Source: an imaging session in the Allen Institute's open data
# A visual cortex neuron receives a 4–5 Hz beat of excitation, but few beats make it burst

The excitation reaching one neuron in the visual cortex of a resting mouse has a pulse. For a few cycles at a time, glutamate arrives together on branches all over its dendritic tree, four or five times a second. The scene sets the tempo but has little say in when each beat falls, and running roughly halves the pulse's power.

The cell's bursts tend to fall on crests of this input, yet the large volleys are a poor guide to how often it bursts. They are as common during natural films, when it rarely does, as during an artificial noise pattern, when it bursts five times as often. Amid all this shared traffic, two synapses on opposite sides of the cell body carry much the same private message, as if one axon had found the cell twice.

## The cell and the experiment

A pyramidal neuron in layer 2/3 of primary visual cortex receives thousands of excitatory synapses, mostly on small protrusions called spines. Its basal dendrites spread around the cell body and collect input mainly from layer 4 and from neighbouring cells. Its apical dendrites climb towards the surface, where they also meet axons from other cortical areas and the thalamus. Inhibitory neurons help decide how much of this excitation becomes spikes.

The neuron here belonged to a four-month-old male mouse in the Allen Institute's open data. Its depth and spiny branches suggest a layer 2/3 pyramidal cell. It carried a green sensor, iGluSnFR4f, which flashes where glutamate lands, and a red sensor, RCaMP3, which reports the calcium that enters with spikes. A two-photon microscope watched two depths at once, about 120 to 140 times a second. At 147 µm below the surface lay the cell body and four stretches of dendrite, here called basal. At 68 µm lay four more, here called apical. The cell body's largest calcium rises appeared in all eight, as expected if they belong to one neuron.

The branches held 231 distinct glutamate sites, 174 basal and 57 apical. The bright ones are probably single synapses, while many dim ones are mostly noise. Output is counted as calcium events, quick rises of at least 20% in the cell body's fluorescence. There were 511. They are probably bursts, and single spikes may go uncounted.

For 65 minutes the head-fixed mouse viewed interleaved stimuli with no task. It saw three clips from the film Touch of Evil, shuffled versions of them, and a five-minute movie of shifting stripes called zebra noise, each five times. It also saw drifting gratings in eight directions, mixed with blank grey screens. It moved on its wheel for only 6% of the time, and slowly, at about 4 cm a second. No pupil or eye measurements were available.

## Apical and basal inputs beat together

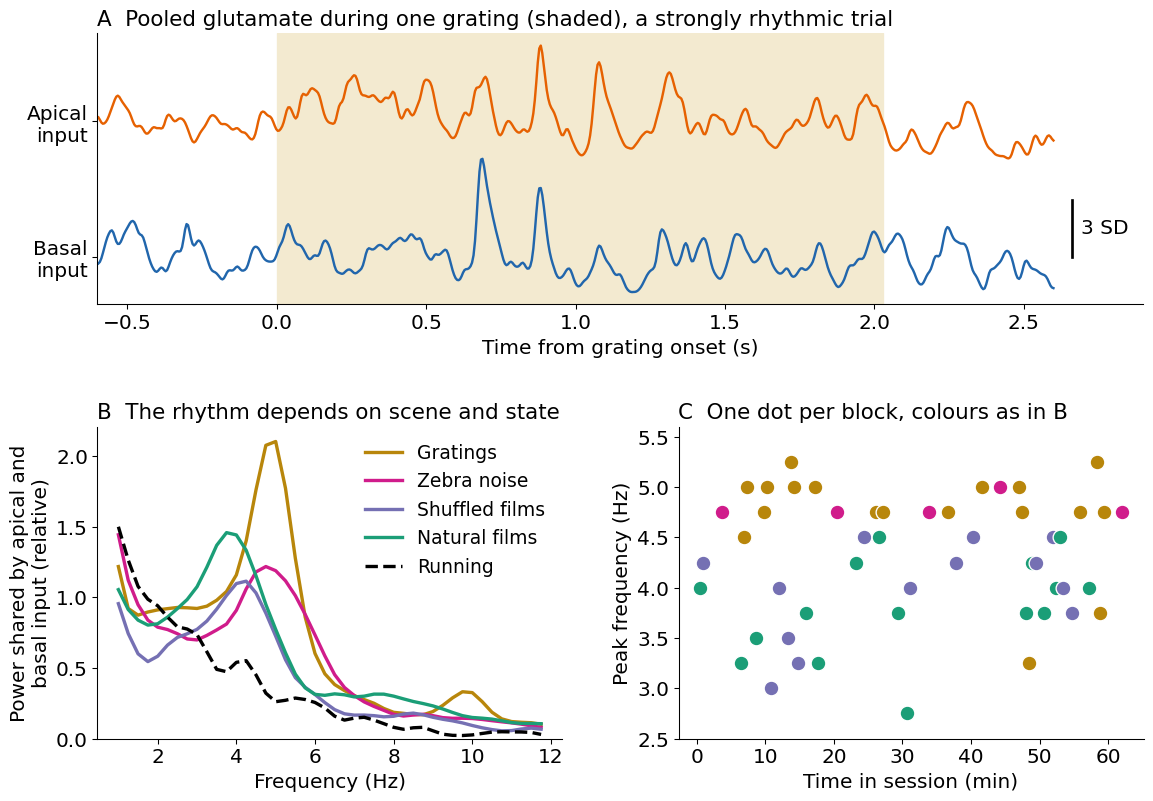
The top panel shows a strongly rhythmic trial, with glutamate pooled over the sites at each depth and scaled in standard deviations (SD). Peaks about 200 ms apart appear at both. Across the session, apical and basal input correlated at about 0.2, or 0.38 when the most synchronous sites were given more weight. Neither led the other by more than about 5 ms. Volleys, meaning peaks of pooled input more than 3 SD high, came about 18 times a minute. They lasted about 50 ms, including the blur added by the measurement.

Participation was broad. Of the 231 sites, 157 followed the 3–6 Hz fluctuations at the other depth, and none ran in opposite phase. The share was 68% among both apical and basal sites. It rose from 34% in the dimmest third of sites to 97% in the brightest third, so nearly every site that could be seen well took part. Each did so loosely: the median site correlated with the other depth's rhythm at only 0.03. The beat probably emerges from many small biases in timing, though glutamate spilling from other cells' synapses may add to it.

Tissue movement is an unlikely cause. Sideways movement brightens sites on one flank of a dendrite and dims those on the other. That signature was present, but it peaked at 7 Hz, perhaps the heartbeat, and was almost unrelated to the rhythm. Vertical movement is harder to exclude, but it would not readily explain a tempo that changes with the picture.

Other work has described a 3–5 Hz oscillation in the membrane potential of mouse visual cortex neurons (Einstein and colleagues, Journal of Neuroscience, 2017). It has been tied to the loop between cortex and thalamus (Nestvogel and McCormick, Neuron, 2022), though its origin is debated. The present rhythm is probably that oscillation seen at the synapses. If so, its excitation reaches both parts of the tree at once.

## The scene sets the tempo but times few of the beats

In the still mouse the rhythm peaked at 3.75 Hz during natural films, about 4 Hz during shuffled films, 4.75 Hz during zebra noise and 5 Hz during gratings. The lower panels of the figure show that these differences recurred through the hour (gratings against films, p < 0.001). Gratings also strengthened the rhythm. Shared power at 3–6 Hz was 2.2 times that on blank trials (p = 0.03), although a weaker peak near 4 Hz remained with the screen plain grey.

The inputs were not copying a flicker. The gratings drifted at 2 cycles per second, which would drive responses at 2, 4 or 6 Hz, but not at 5. A grating's appearance did start the circuit ringing: glutamate began to rise after about 70 ms and peaked at 95, 280 and 460 ms. Later beats fell at different moments on each trial. Only 13% of the rhythm's power repeated from one showing of zebra noise to the next, 11–23% for the shuffled clips and 1–6% for the natural ones. Shifts of gaze could account for some of that variability.

This is how a circuit with its own resonance would behave. A plausible guess is that stronger visual drive shortens the silent phase of each cycle. Familiar stimuli are known to evoke 5 Hz oscillations in this area (Journal of Neuroscience, 2021; PMC8018737), but this mouse's viewing history is unknown. The rhythm was already present in the first quarter of the session. It was about 40% stronger in the last, but so were slower fluctuations, so the growth need not reflect familiarity.

## Running weakens the beat without removing excitation

While the mouse ran, shared 3–6 Hz power fell to 44% of its resting level, or about half when the same stimuli were compared. It fell in each of five bouts of wheel movement, one of them only fidgeting, to between 36% and 63% of the level in nearby still periods. Shifting the running record in time never produced so large a drop.

The synapses had not simply faded from view. Slower shared fluctuations, at 0.5–2 Hz, kept 119% of their resting power, and mean glutamate rose by about 7%, a change small enough that movement could contribute. Output did not rise. There were 14 calcium events against about 26 expected from the stimuli on screen, too few to be sure of a fall.

Arousal is known to shift thalamus and cortex from synchronous towards steadier firing, which probably explains the change. The evidence here amounts to under four minutes, mostly from the middle of the session.

## The cell prefers noise to natural films

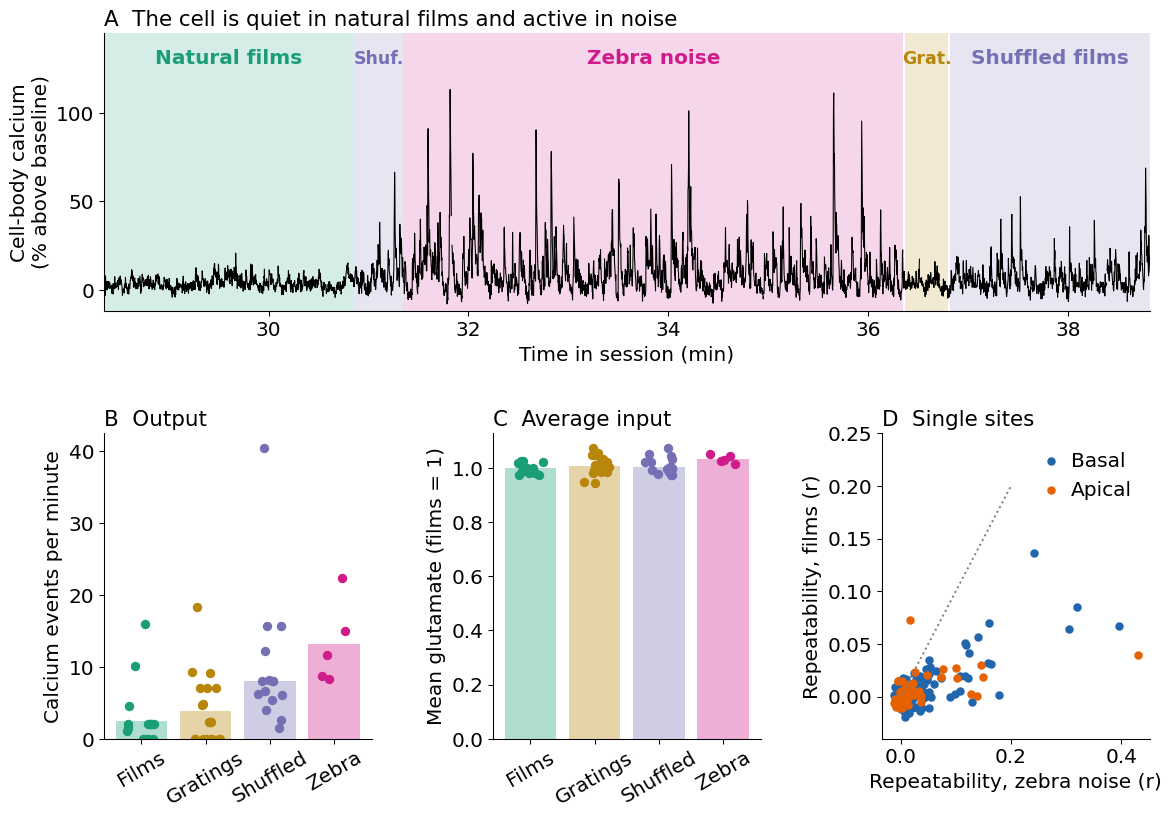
The neuron produced 13.2 calcium events per minute during zebra noise, 8.0 during shuffled films, 3.8 during grating blocks and 2.4 during natural films. The top panel shows ten minutes of this, and each dot in the two bar charts is one block. Shuffled clips beat their intact counterparts in 13 of 15 matched showings (p < 0.001). The order was the same with running excluded. Events became rarer over the hour as the red signal faded, but the preference held: after the first 13 minutes, noise gave 10.9 events per minute and films 1.2.

Average glutamate barely registered the difference. With slow drift allowed for, it was 3% higher in zebra noise than in natural films, and no higher in shuffled films. Measurement noise adds a constant floor to this signal, so the true changes are larger. Large flashes at the bright sites, which stand clearer of that floor, were 17% more frequent in zebra noise, and again no more frequent in shuffled films. Even the 24 sites that followed zebra noise best raised their average by only 15%.

What differed more was how faithfully the synapses followed the screen. Over equal three-minute samples, 88 sites repeated their response from one showing to the next in zebra noise, against 23 in natural films. In the last panel nearly all the responsive sites fall below the dotted line of equality. The best reached a correlation between showings of 0.43 in noise and 0.14 in films. The cell body's response repeated weakly in noise (0.07, p < 0.001) and barely in films (0.02).

A spike threshold can turn a modest rise in a few well-timed inputs into a large rise in output, and that probably accounts for the response to noise. It does not explain the shuffled films, which tripled output although only a dozen or so sites followed them repeatably. Unseen synapses or weaker inhibition may be responsible. Noise and films were not matched in contrast or display size, so the cell may simply favour sharp edges and rapid change.

## Most volleys bring no burst, but bursts fall on input crests

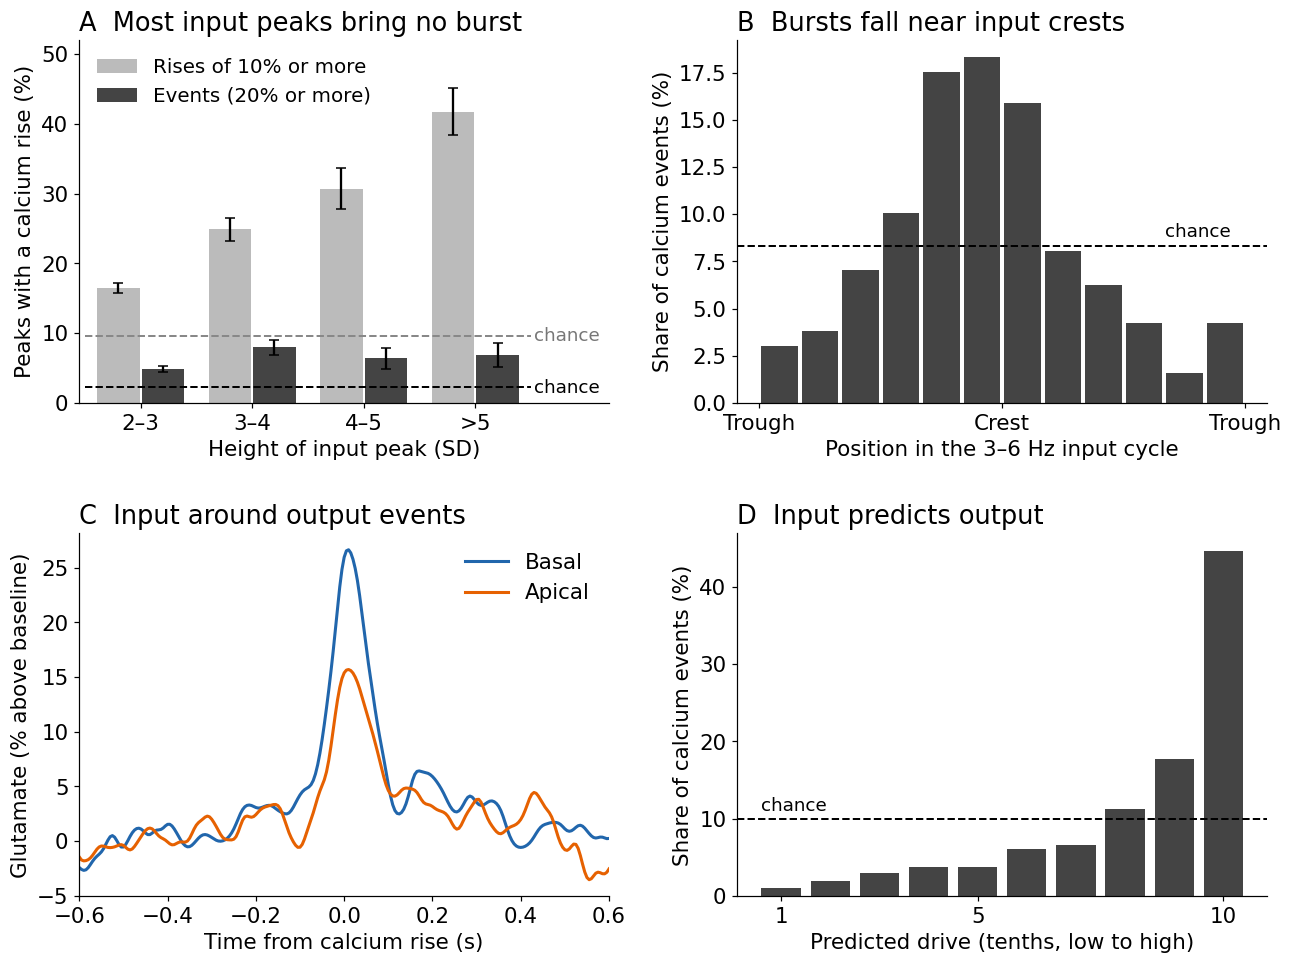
The dark bars in panel A show how seldom a surge of input brought a burst. Of 1,149 volleys, 7% had a calcium event within 80 ms, against 2% by chance. Peaks of 2–3 SD succeeded 5% of the time and taller ones 6–8%. Height seems to matter so little partly because the tallest came when events were rare: late in the session, and two to three times as often in natural films as in zebra noise. For a given stimulus and time, each extra SD raised the odds of an event by about a fifth.

Smaller responses followed height closely. Counting calcium rises down to 10%, which admits some noise, success climbed from 16% for the smallest peaks to 42% for the tallest, against 10% by chance (pale bars). The average calcium rise grew from 2.4% to 6.9%, and it outlasted the glutamate flash, so it was not green light leaking into the red signal. Tall volleys therefore probably often trigger single spikes too small to count as events.

When the cell did burst, it was usually near a crest of input. Only 17% of calcium events coincided with a full volley, but 76% fell in the half of the 3–6 Hz cycle around a crest, against 50% by chance (panel B). This was equally true in rhythmic and irregular stretches, so a surge seems to time a burst whether or not it belongs to a train.

How often a volley succeeded depended on context. Volleys were equally frequent in zebra noise and natural films, about 19 per minute, and the average calcium rise after them was fairly similar. Yet 10% brought a burst in noise and 3% in films, much as the cell's overall burst rates differed. Volleys that succeeded also carried more glutamate over the surrounding 200 ms than failures of the same height (p = 0.005).

In cortex, synchronous excitation usually recruits inhibition within milliseconds. A reasonable guess is that each volley brings its own brake, leaving time for a spike but rarely for a burst. Einstein and colleagues found that this oscillation makes visual neurons less responsive, although this cell burst no less often when the rhythm was strong. Inhibition was not measured here.

## A scattered set of synapses predicts the output

Around calcium events, glutamate rose by 27% on the basal branches, for about 100 ms, and by 16% on the apical ones (panel C above). A weighted sum of all sites predicted the cell body's calcium influx with a correlation of 0.22, in stretches of time not used to set the weights. Input shifted in time predicted nothing. The tenth of moments with the highest predicted drive held 45% of the events, and the lowest tenth held 1% (panel D).

The 42 most synchronous sites, spread over all eight stretches, did almost as well as the whole set, and even their plain average reached 0.19. The other 189 together reached 0.14. Most of the 42 were bright, and the 42 brightest sites did equally well, so they may be the best seen rather than the most influential. Apical sites were as informative as basal ones: the 57 apical sites reached 0.17, while random sets of 57 basal sites reached 0.13 to 0.17.

So few synapses are unlikely to control the cell alone. More probably they act as a sample of the network activity that reaches thousands of others, which would explain why either part of the tree tells much the same story.

## Two distant synapses seem to share an axon

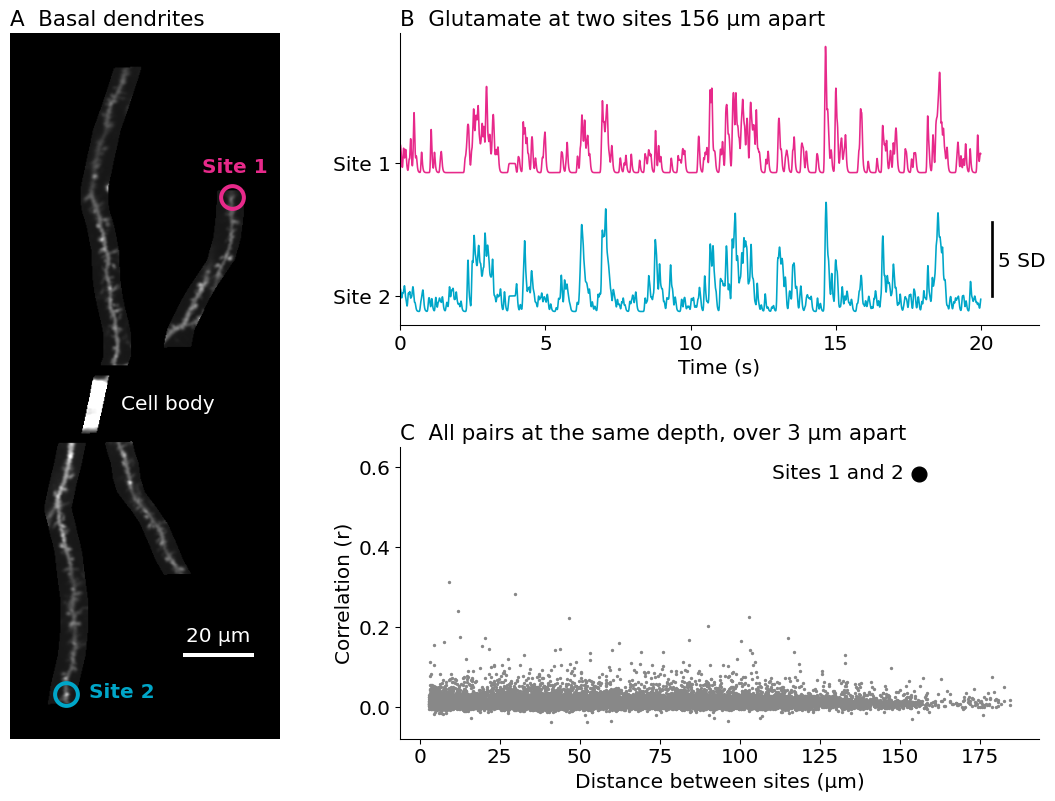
Most pairs of sites were nearly independent. Among 26,316 pairs, leaving out immediate neighbours, the median correlation over tenths of a second was 0.008. One pair reached 0.58, far beyond the runner-up at 0.31. Its members lay 156 µm apart on different basal branches, about 74 and 87 µm from the cell body on opposite sides. When either had a large burst of glutamate, the other was active within 50 ms in 80–87% of cases, against 9–14% by chance.

Similar visual preferences cannot explain this. During zebra noise the two correlated at 0.66 within a showing but only 0.13 across showings, so they shared the accidents of each trial. The link held for every kind of stimulus (0.52 to 0.65) and in every quarter of the session. It remained at 0.54 after allowing for all other sites, which argues against the common rhythm or movement. Sites within 5 µm of either member correlated with the far partner at 0.06 or less. Nor were the two merely echoing the neuron's own bursts, since only 20% of their largest joint bursts came with a calcium event.

The simplest explanation is one presynaptic neuron with two contacts. Connected cortical neurons are known often to share several synapses, but only anatomy could rule out two tightly coupled source cells here. This source appears well matched to its target: the two sites ranked second and fourth of 231 in their correlation with the cell's output. A weaker candidate pair, at 0.29, joined an apical site to a basal one.

## Neighbours on a branch are no more alike than distant sites

Location along a branch said little about what a synapse carried. Among sites that followed zebra noise, those 3–10 µm apart on one branch correlated at 0.030, against 0.029 with positions shuffled (p = 0.24). Their responses to the noise were no more alike either. Closer pairs were somewhat more similar, but light spilling between neighbours could produce that. The basal sites did seem to split into two opposed teams, but membership followed which flank of the dendrite a site lay on, the mark of tissue movement.

Gratings showed a similar mixture. Only 25 sites distinguished among the directions, and their preferred orientations spanned the range, though 11 lay near one axis. The cell body responded to gratings (p = 0.002) with no detectable preference among them (p = 0.74). Neighbouring spines in mouse visual cortex have been reported to share receptive field position more than orientation (see Nature Communications, 2021; PMC8239006). Receptive fields were not mapped here, and so sparse a sample could miss small clusters. The likely reason for the mixture is that each branch samples many unrelated axons passing through the same tissue.

## What this neuron suggests

This is one cell in one mouse, seen through a small fraction of its excitatory synapses. It shows that a rhythm shaped by scene and behaviour reaches apical and basal branches together. Surges of excitation help time the cell's bursts, but neither their number nor the average excitation accounts for how often it bursts in different scenes. The interpretation, still a guess, is that inhibition cuts most network volleys short after a spike at most, while bursts need longer-lasting drive. Recording voltage or inhibitory input alongside glutamate would test it.

